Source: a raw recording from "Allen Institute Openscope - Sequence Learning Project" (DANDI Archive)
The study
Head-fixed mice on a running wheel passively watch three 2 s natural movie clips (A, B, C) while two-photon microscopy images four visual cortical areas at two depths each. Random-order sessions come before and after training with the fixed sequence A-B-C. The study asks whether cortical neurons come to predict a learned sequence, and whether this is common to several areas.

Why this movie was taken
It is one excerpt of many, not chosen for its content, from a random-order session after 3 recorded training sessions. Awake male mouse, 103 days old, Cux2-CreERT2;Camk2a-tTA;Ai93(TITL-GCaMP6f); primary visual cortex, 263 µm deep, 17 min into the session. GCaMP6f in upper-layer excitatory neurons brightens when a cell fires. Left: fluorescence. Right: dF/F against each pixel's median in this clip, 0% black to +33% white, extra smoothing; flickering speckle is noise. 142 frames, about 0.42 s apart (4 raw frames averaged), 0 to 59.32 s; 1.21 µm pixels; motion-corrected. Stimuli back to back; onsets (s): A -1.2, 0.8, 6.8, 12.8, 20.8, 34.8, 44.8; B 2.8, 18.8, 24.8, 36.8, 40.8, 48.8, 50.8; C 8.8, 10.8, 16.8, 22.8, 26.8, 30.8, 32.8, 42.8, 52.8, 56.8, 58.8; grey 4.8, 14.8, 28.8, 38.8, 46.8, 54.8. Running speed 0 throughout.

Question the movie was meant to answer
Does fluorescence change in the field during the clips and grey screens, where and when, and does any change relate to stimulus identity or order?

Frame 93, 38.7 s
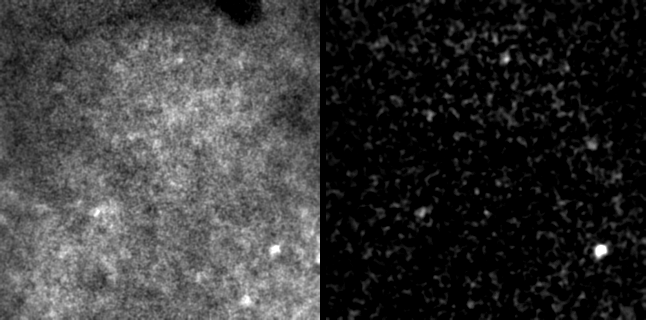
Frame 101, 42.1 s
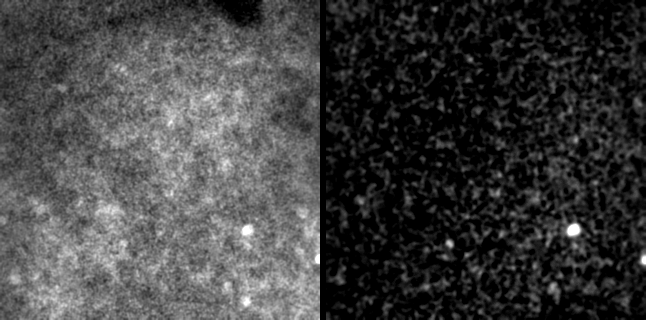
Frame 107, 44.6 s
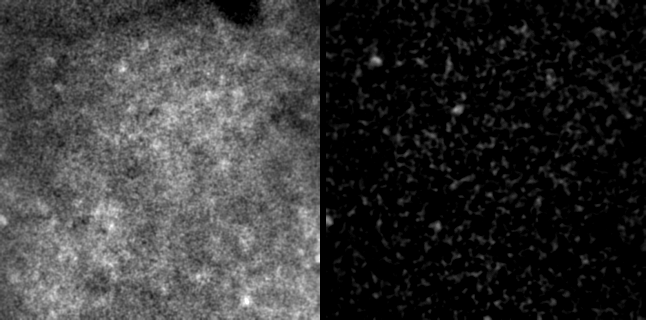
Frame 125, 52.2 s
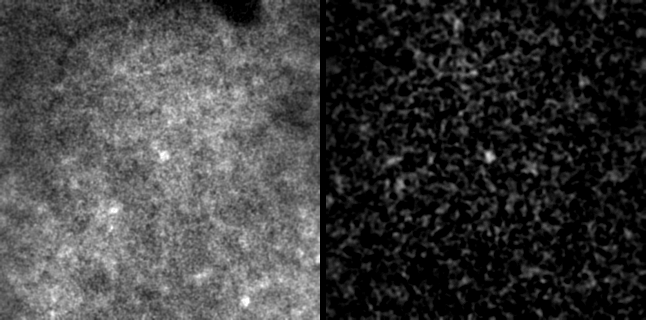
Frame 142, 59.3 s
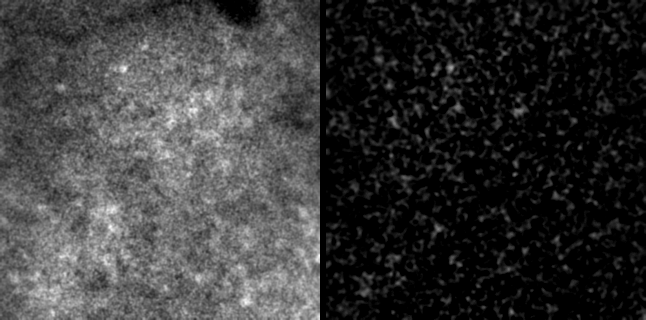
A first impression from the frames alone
From about 40 s the clip code seems to change members rather than only lose gain, as a gaze shift could cause. Seen: after the grey-screen bursts at 40.0-40.8 s, the usual mid-B upper cells are missing at 41.7 s. In the C at 42.8 s the usual early-, mid- and late-C cells are at or near baseline. The lower-corner and late-A cells do not fire in the A at 44.8 s, although the corner cell had already missed the A at 34.8 s. In the same period a low soma that had not marked C before fires about 1 s into each of the last three Cs (43.8, 53.9 and about 57.6-58.1 s). The field-wide dF/F keeps its usual course. Inference: losses across A, B and C argue against adaptation to repeated C alone. A consistent new C-locked cell argues against a pure drop in gain. A change of eye position would put other parts of each scene on these receptive fields, so old cells would drop out and new ones lock while whole-screen luminance signals stayed the same. The return of the mid-field C cell at 53.4 s could then be a partial return of gaze. Arousal change plus chance recruitment remains possible.

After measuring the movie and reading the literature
Different neurons mark the same clip after 40 s
In one minute of imaging in a mouse's visual cortex, most neurons that had marked clip C stopped doing so after about 40 s while one other began firing one second into each of the last three Cs; that cell's site also fired at the same moment of C five days later, so it is better read as a cell that comes and goes than as one newly recruited by an eye movement, though eye position was not available.

The test that would settle the cause, alignment to eye position and pupil, cannot be run on this movie. What can be settled is whether clip C changes the cells that mark it. It does, mainly by loss. Seven cells that responded in at least three of the first seven Cs gave 7 responses in the last three, where 22 were expected; this is the lowest of 120 choices of three trials when cells are reselected for each choice (ranks 1, 3 and 1 at three thresholds). One cell of 84, a low soma about 12 µm from the early-C cell, went from none of seven Cs to three of three, one second after onset. With the boundary left free the C split has p = 0.014. Brain movement is not the cause: structure and position are stable.

The claim should go no wider. Without the low soma the late Cs barely resemble each other (0.12-0.15), so there is one newcomer, not a new set. Two old C cells return in part. B and A lose cells too: 2 hits in 27 late B cell-trials and none of 4 in the A at 44.8 s. Activity nearly stops at 45-50 s, and field-wide dF/F for B is halved while C's is kept. The corner A cell was already lost at 34.8 s.

One shared gain does not fit, since one cell rises and output recovers at 56.8 s without most old members. A lasting gaze shift is possible but not favoured. Two usual B cells fire at their usual delays between the changed Cs, which is thin evidence. Stronger, in a movie of the same field five days later the matched site fires one second into C: first of 75 transferred sites, p = 0.0014, or 0.0048 without its single strong event, and it too fades after the first Cs. The newcomer is probably an intermittent C cell, though it was not C-locked on day 101 (p 0.30), and gaze could drive its bouts.

Averaging four frames and smoothing blur timing but cannot produce a 0/7 to 3/3 change. The median baseline and fixed contrast are the same throughout. The 59 s excerpt matters more: with ten Cs, a long-term fluctuation can look like a switch.

The nearest opened paper, PMC8397750, describes fixed-time episodes in V1 with separate gain across weeks; PMC9481246 links loss of similarity between repeats within sessions to pupil change. What is left is one fast example, unmatched in the four other movies with enough Cs. Its mechanism is untested.

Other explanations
1. Sustained gaze shift at about 40 s, about 22%; untested. For: losses in A, B and C, one C cell gained, C field-wide course kept. Against: 2 of 9 usual B cells fire at usual latencies between the changed Cs at 42.8 and 52.8 s; 2 old C cells return; the low cell has the same latency on day 108; no running. These are few cells; a small shift could spare them, and the day-108 bouts could follow gaze.
2. Drop in arousal with one shared gain, about 8% alone. For: almost no activity at 45-50 s, B field response halved, broad losses. Against: low soma 0/7 to 3/3; output back to 85 at 56.8 s with most old C cells missing. A gain drop plus one chance newcomer falls under rival 3.
3. Broad low-drive spell plus chance recruitment of one unreliable cell, picked from 84 afterwards, about 12%. For: late-late similarity rests on that cell. Against: such a cell exists for only 4 of 120 triples, although the triple here was noticed after the fact.
4. Movement, focus or neighbour spill, under 3%.
5. Adaptation to C or sequence learning, under 3%: A and B also lose cells, order was random.

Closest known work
Nearest, PMC8397750 (opened at passages): mouse V1, two-photon, repeated natural movie; episodes fixed in time whose gain varies separately across weeks. Same: fixed latency, separate gain. Left as new: one example within a minute, during random-order clips.
PMC9481246 (opened at passages): V1 similarity between movie repeats falls with pupil change, also within blocks; supplements plot eye position against setpoint similarity. Differs: Neuropixels, no single-cell swap in a minute in the passages read.
PMC8397766 (opened at passages): V1 movie responses drift over weeks; large eye movements rare in four mice. Differs: across sessions.
PMC7018721 (search opening only): sparse, variable V1 neurons represent natural images.

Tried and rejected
Movement and focus change; neighbour spill. A first ROI list counted the low soma twice; removed. The nine-cell dropout test (6 hits, about 18 expected) used cells picked for early firing; replaced by the reselected held-out test. My first reading that B kept its code was too strong: 2 hits in 27, and the 0.69 similarity of B at 50.8 to B at 2.8 rests mainly on one cell. Alternation on day 108: absent. Day 101 C locking: absent, p 0.30; a bright event there belongs to a cell about 20 px away. Several day-103 C cells are not C-locked on day 108; depth mismatch may explain it.

